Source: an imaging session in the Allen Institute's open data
# A motor cortex neuron that answers the water port it is meant to steer

In this session one neuron in a mouse's motor cortex was wired to a motorized water port. The brighter the neuron's calcium signal, the faster the port moved toward the mouth. The mouse earned water on 107 of 118 trials, which looks like mastery.

Yet the neuron became less active as the session went on, and its resting glow supplied most of the port's movement. Its bursts tended to come after the port was already near, so influence may have run both ways, from cell to port and from port to cell. The neuron also began with a second response, a burst each time the port was pulled away. That response all but vanished within 22 minutes, while the burst during the approach survived. In this one mouse, a motor cortex neuron kept one response and dropped another, and a brain–computer interface succeeded with little sign of new learning.

## The circuit and the task

Layer 2/3 of motor cortex receives input from sensory cortex and thalamus and passes signals to the deeper neurons that command movement. The 157 cells described here lay 122 micrometres deep in primary motor cortex, near the top of that layer, in a ten-month-old male mouse. They were excitatory neurons, marked through the Camk2a gene, and carried the calcium indicator GCaMP8s tethered to ribosomes to concentrate it in cell bodies. They were imaged 58 times a second. Activity is given as a percentage rise above a cell's resting brightness. A "burst" is a calcium rise above 55%, probably several spikes.

Each trial began with a tone. The chosen cell, called the conditioned neuron, then had 10 seconds to advance the port 7 mm, after which a lick released water. At least three seconds later, once the neuron was quiet, the port withdrew and the next tone followed. The port's drive signal typically followed the neuron by 45 milliseconds.

In the published version of this task, mice get a new neuron each day and raise its activity about 2.2-fold within 40 trials, while most neighbours change little (Daie and colleagues, 2026 preprint, PMC12991118). This mouse's training history is not recorded, but it had been on water restriction for almost six months, so it probably knew the apparatus. All measurements below come from this one session.

## The neuron's resting glow did most of the work

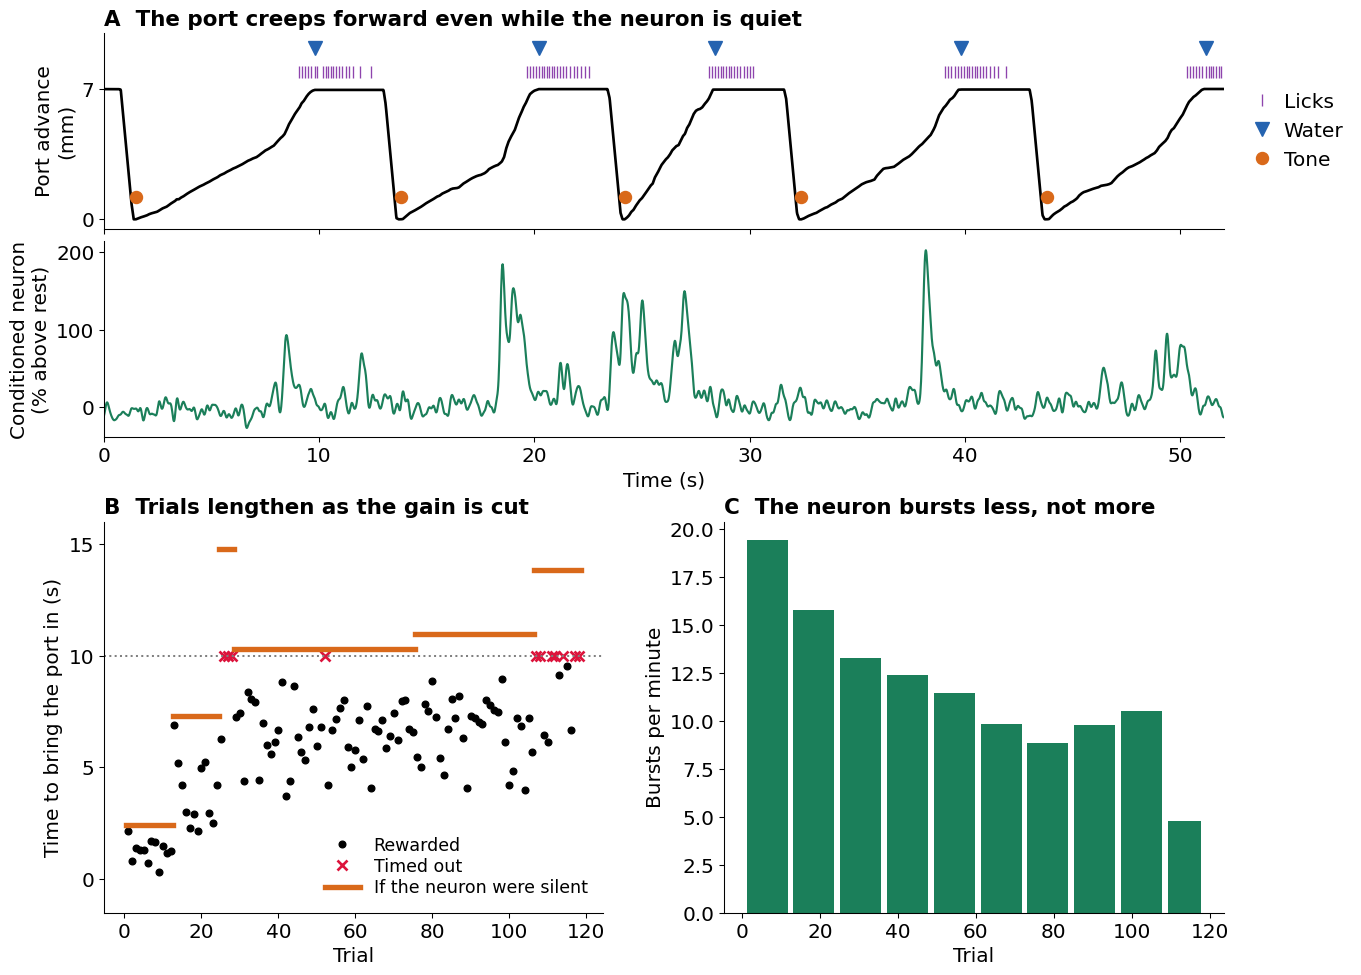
The port kept creeping forward when the conditioned neuron was quiet (panel A). In the published task, movement starts only when the cell exceeds its median brightness at rest. Here the threshold lay about 30% below the cell's resting level. Through the long middle of the session, trials 29 to 106, resting fluorescence supplied 63% of the port's travel.

The gain, meaning port speed per unit of brightness, was changed five times and ended 4.6 times lower than it began. A completely silent neuron would have delivered the port in 2.4 seconds at first, and in 7.3 seconds during trials 13 to 24 (panel B). In the middle stretch it would have needed 10.3 to 11 seconds, barely past the deadline. A little activity was therefore enough, and 77 of those 78 trials succeeded, in a median of 6.8 seconds. After the final cut in gain, only 5 of 12 did.

The neuron did not rise to the growing demand. It burst 18 times a minute in the first 24 trials and 7.5 times a minute in the last 24 (panel C). During a short rest before the task it had burst about 10 times a minute, so the decline may largely be a return from an excited start. Fading of the image is an unlikely cause, since the cell's resting brightness fell only 5% and its typical burst shrank only from 118% to 103%.

One result hints at learning. After a small cut in gain at trial 76, the neuron's activity in the two seconds before water rose from 30% to 42% (p = 0.04, in a window chosen afterwards), the fourth largest increase among the 157 cells. But activity in the final second did not rise, and a lower gain itself favours finishes that contain more activity. A plausible reason for the weak learning is that water came almost regardless of when the neuron fired, leaving little for reward to select.

## The neuron bursts as the port draws near

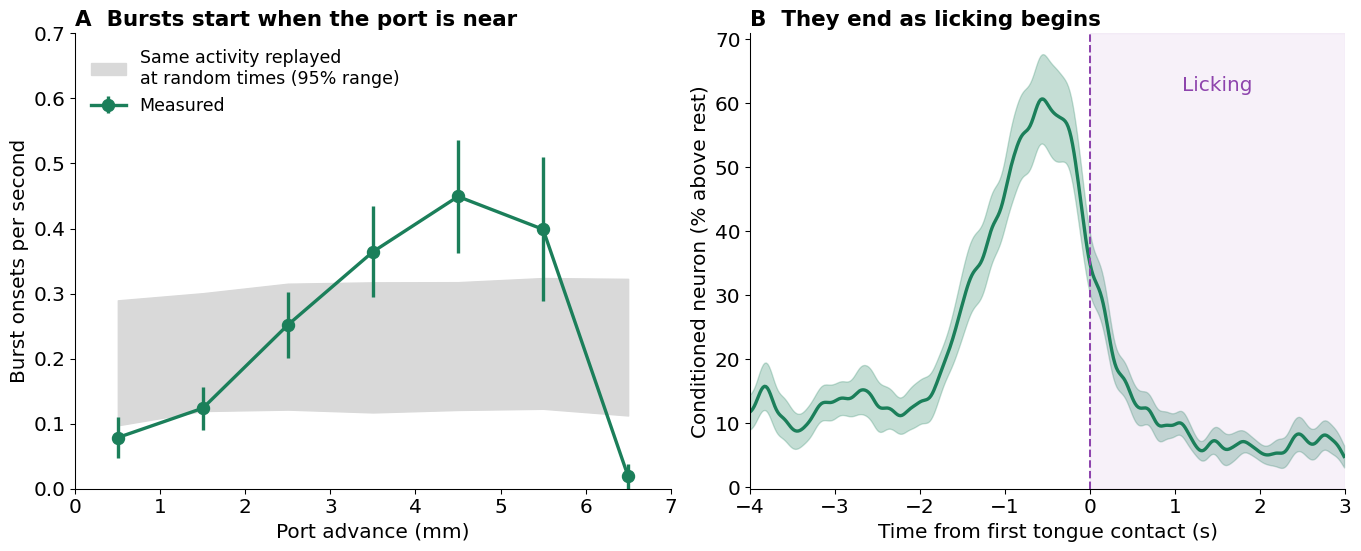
The conditioned neuron's bursts gathered late in the port's approach. From trial 25 onward, when not already bursting, it began 0.11 bursts per second while the port was in the first 2 mm of travel. Between 3 and 6 mm the rate was 0.40 per second, nearly four times higher. In the last millimetre it began just one burst in 53 seconds of accumulated time. The tongue first touched the port at 6.3 mm on average. The neuron's activity peaked about half a second before that contact and fell away as licking began.

A cell that drives a port will inevitably be active before the port arrives. Indeed, the neuron's own activity, replayed through the same control rule at random times, peaked at 35% just before the port came within reach, against the measured 61%. But the replays did not reproduce where bursts began. They gave a near-to-far ratio of 1.1, and none of 1,000 approached the measured 3.8.

Nearness and waiting time grow together, however. Port position predicted bursts better than time since the tone did, but mainly because of the silence in the last millimetre, when the mouse was licking. Before the first lick its advantage was slight, so the neuron could be following mounting expectation as well as the port itself.

The timing was useful, but only modestly. Randomly timed activity would still have won about 94% of the middle trials, taking 7.7 seconds instead of 6.8. Nor did a near port guarantee a burst. On all 11 failed trials the port passed well into the favoured zone, and on nine of them no burst began there.

A plausible mechanism is positive feedback through the animal. Resting glow brings the port near, the mouse senses it and prepares to lick, the neuron bursts, and the port speeds up. Licking then coincides with the neuron's silence, which ends the surge. In the published apparatus a pole on the port signals its approach to the whiskers, and whisker sensory cortex is known to excite layer 2/3 of whisker motor cortex (PMC5196025). That this route operates here is a guess. The neuron could be reporting touch, or taking part in a movement that the near port provokes.

## The response to the departing port dies away

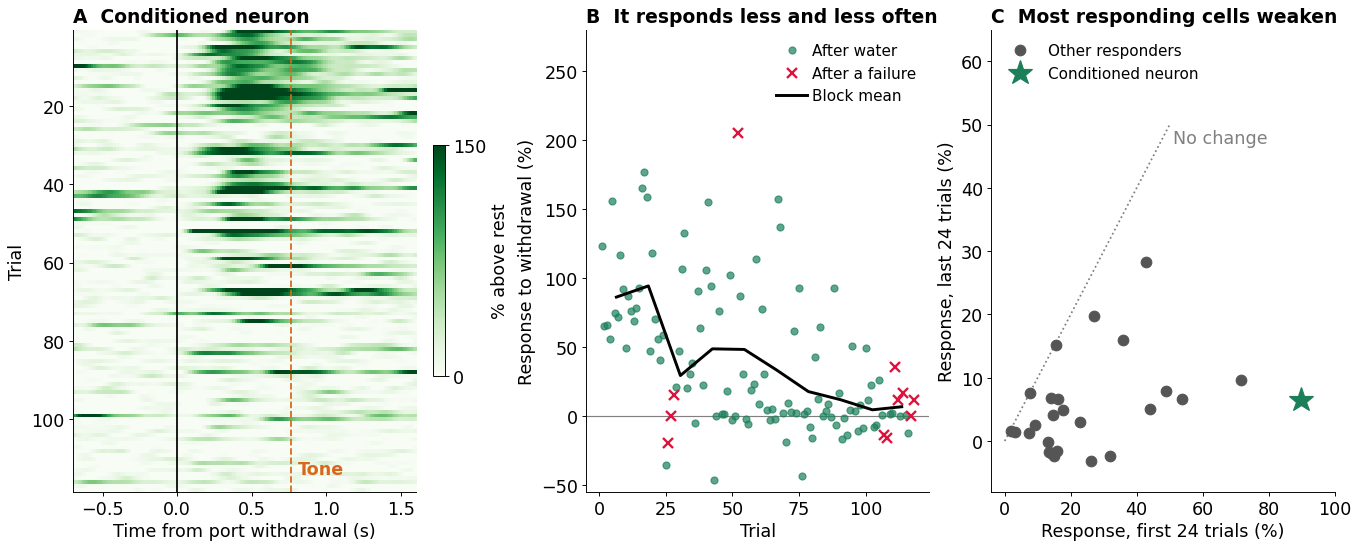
Early in the session, the most dependable trigger for the conditioned neuron was the port leaving. It responded to all of the first 24 withdrawals, rising by 90% on average. The response reached half its height in 0.26 seconds and peaked at 0.41 seconds. The tone came only at 0.76 seconds, so what might pass for a response to the start of the trial preceded it. Across the whole field, just one cell showed a further rise after the tone, although withdrawal responses could hide others.

Because the port waited for the neuron to be quiet before withdrawing, some rebound was to be expected. But quiet moments with the port standing still were followed by a rise of only about 20%. The neuropil, the mesh of fibres around the cell, contributed about 2%.

By the last 24 withdrawals the response averaged 7%, and it declined mainly by failing outright. The neuron answered, with a rise above 25%, on 17 of the 35 withdrawals that followed the first 24, on 9 of the next 35, and on 4 of the last 24. Its successful responses stayed near full size, at 91% and 83%, until the last few, which were small. The response also lapsed during trials 25 to 28, but three of those were failures, after which the port withdrew from well short of the mouth. The late decline was just as deep on rewarded trials alone.

Withdrawal also became more predictable. It came a median of 11 seconds after water in the first dozen trials, and usually 3.2 seconds after it from trial 25 on. Yet the response was still full-sized in trials 13 to 24, when the wait had already fallen to 3.7 seconds.

The loss extended through the circuit. Of 26 cells that responded to withdrawal, 12 weakened significantly and none strengthened, though a few kept most of their response (panel C). Their average response fell from 24% to 6%. These cells had not simply stopped working. The most strongly modulated cell in the field lost most of its withdrawal response, from 70% to 10%, while its response around licking grew from 137% to 221%. The conditioned neuron likewise still reached 49% during the near approach in the last 24 trials.

The failures were partly shared. In mid-session the other responders rose by 19% when the conditioned neuron answered and by 10% when it did not. The four largest early responders after the conditioned neuron were also cells that fired as licking began. One guess is that the mouse at first reached after the departing port and then did so less and less often. That would explain the outright failures better than a steady weakening of synapses would. The mouse may have habituated or grown less thirsty, and the session cannot separate these.

The burst faded even though it was useful. Its tail outlasted the tone and gave the port a head start. In the middle stretch, trials that followed a withdrawal response took a median of 5.8 seconds, against 7.2 for the rest.

## Water ends one phase of the licking sequence

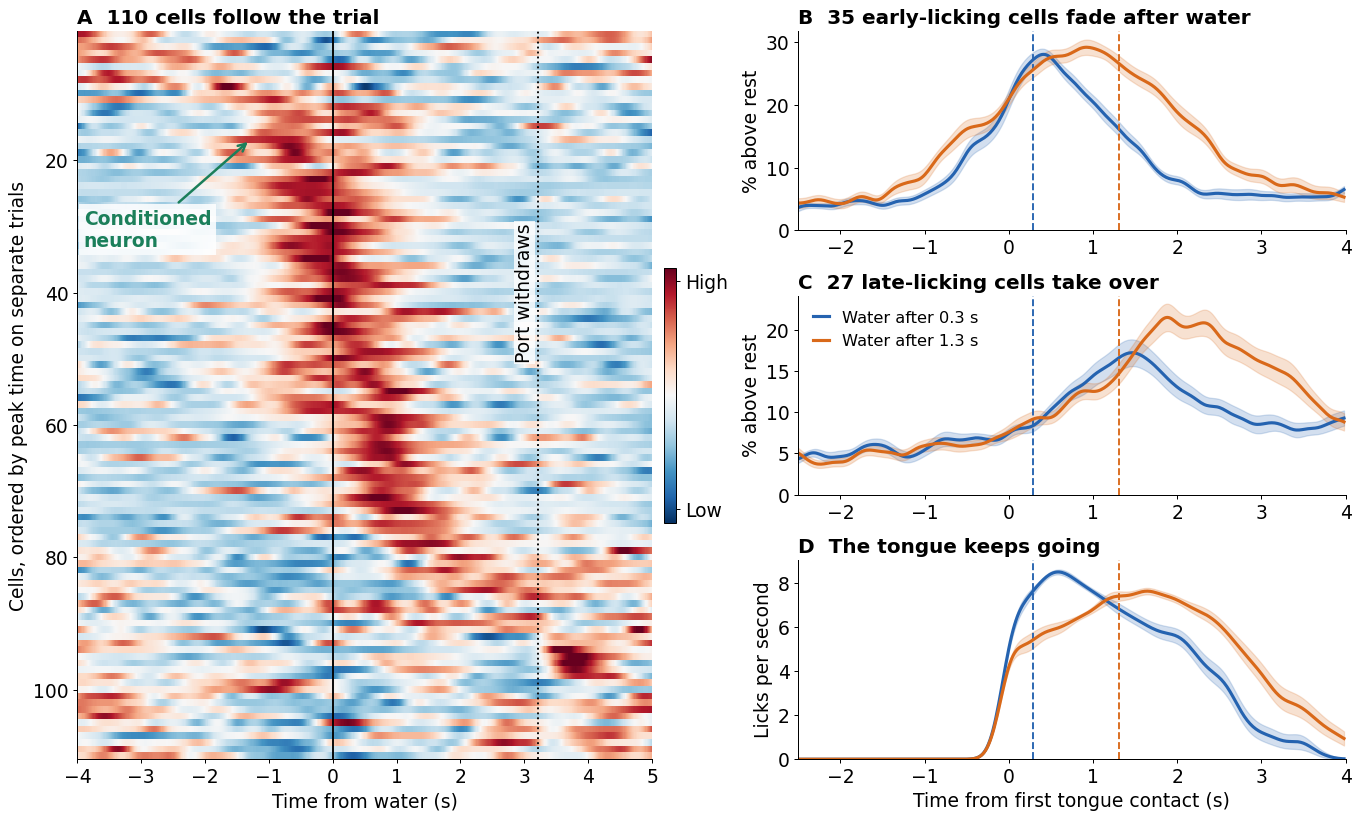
The conditioned neuron is an early member of a much larger, continuous sequence. Of the 157 cells, 110 (70%) followed the trial more closely than chance allows, or about 60 if only clear calcium transients are counted. Of the 110, sixteen, including the conditioned neuron, peaked during the final approach. Another 35 peaked around the moment of water, early in the licking bout, and 27 peaked half a second to two seconds after it. The remaining 32 peaked around withdrawal or while the port was distant. Peak times repeated between separate sets of trials to within a median of 0.33 seconds.

Participation was broad but very unequal. Only 33 cells swung by more than 20% over the average trial. Five cells carried 65% of all the trial-locked variance, and one alone carried 44%. The conditioned neuron ranked thirteenth in size of swing.

The mouse's first lick led the water by anything from an instant to over two seconds, which helps separate the effects of licking from those of reward. The 35 early-licking cells rose around the first contact whatever the wait, but their decline waited for the water. When water came 0.3 seconds after contact, they fell to half their peak at 1.3 seconds. When it came at 1.3 seconds, they held on until 2.2 seconds (panel B). On four bouts that brought no water they lasted 2.7 seconds.

These cells do not simply count licks. Just over a second after water they had dropped to about a third of their earlier level, although the tongue was still making six contacts a second (panel D). They may belong to the effort of reaching for the port, which gives way to drinking. The port completes its travel just as water arrives, so either event could be the signal to switch.

The 27 late-licking cells look at first like reward cells, and they too peaked later when water came later (panel C). But they did not need water. They rose fully on three of the four dry bouts, and barely at all on six failed trials without licking. On this small sample, they appear to mark a later phase of the mouth's action.

## Drinking activity drops early in some cells and builds slowly in others

The population active during drinking changed over the session. Thirty-three cells shifted their activity in the 2.5 seconds after water, against about six at randomly chosen moments of the trial. Eighteen weakened and 15 strengthened, on different schedules.

Most of the losses belonged to the first dozen trials, when the gain was highest and the port rushed in about 1.3 seconds after the tone. The weakening cells averaged 29% during those trials and 16% over the next dozen. From trial 13 onward, only four cells weakened. The early activity may therefore have been a reaction to the port's sudden arrival, or to the first water of the session.

The gains built up gradually. The strengthening cells averaged 9% up to trial 25, 14% in trials 29 to 42, 19% up to trial 75 and 24% thereafter. Their activity during the rest of the trial stayed level. Seven of them were late-licking cells.

The mouse made 15.5 licks in that window over its first 24 rewards and 15.6 over the next 24, but only 13 over the last 24, so its drinking did change. Drift in focus is another rival, because resting brightness changed by between −21% and +58% across most cells. However, changes in brightness did not predict changes in response (correlation 0.10), and the gainers included cells that dimmed as well as cells that brightened. A slow change in thirst, posture or the way the mouse drank could produce the gains, as could altered synapses.

## Small teams, and a conditioned neuron outside them

Most cells fluctuated independently once their average responses to task events were set aside. Among the 74 cells with the clearest signals, the mean correlation between pairs was 0.014. Only 51 of 2,701 pairs exceeded 0.2, although shuffled timing gave fewer than one.

The strong pairs clustered. The two largest teams had about eight cells each, one peaking before water and the other after it. Identified in one half of the recording, they held together in the other half, with correlations of 0.20 and 0.18 within teams and 0.01 between them. The most tightly linked cells did not share imaging noise, so they are unlikely to be overlapping outlines of one cell. The teams probably share inputs or connections tied to particular components of movement.

The conditioned neuron belonged to neither team, correlating with them at only 0.03 and 0.07. In this it was ordinary. The other cells together predicted 9% of its remaining fluctuations and 6% of a typical clear cell's, whereas the field's most strongly modulated cell was exceptional at 52%. Most of the conditioned neuron's bursts were therefore not part of a general wave of activity in this patch of cortex. They may depend on input from elsewhere, or on partners outside the imaged plane.

The single largest shared signal was probably not neural. It jumped in steps, brightening some cells by a few percent while dimming others, as small shifts in focus would. The population counts and correlations above exclude it. Leaving it in would raise the number of trial-following cells only from 110 to 117.

## Nearly a third of the cells showed no clear link to the trial

Forty-seven cells (30%) showed no reliable relation to the approach or to drinking, and only one of them responded to withdrawal. Most were plainly alive: 38 produced at least five clear calcium transients. They were sparse, though, with a median of 9 transients in 22 minutes against about 20 for trial-following cells.

Some may have fired too seldom to reveal a preference, since among cells with at least one transient a minute, 54 of 63 followed the trial. Others may serve movements that this task does not call for. Wholly silent cells are easily missed by this kind of imaging and are not counted here.

## What this suggests about control

The active cells of this superficial layer were organized around the port and the mouth: the port nearing, the tongue reaching, drinking, and the port leaving. The interface tapped a cell early in that chain, and the lenient threshold carried the port to the stage at which the cell tended to fire. Whether the mouse acquired that timing in the first minutes or brought it to the session is unknown. Moving the port independently of the neuron, at varied speeds, would test the interpretation. If the port recruits the neuron, bursts should still come as it passes through the 3 to 6 mm zone, however long it took to get there and even when they no longer move anything.

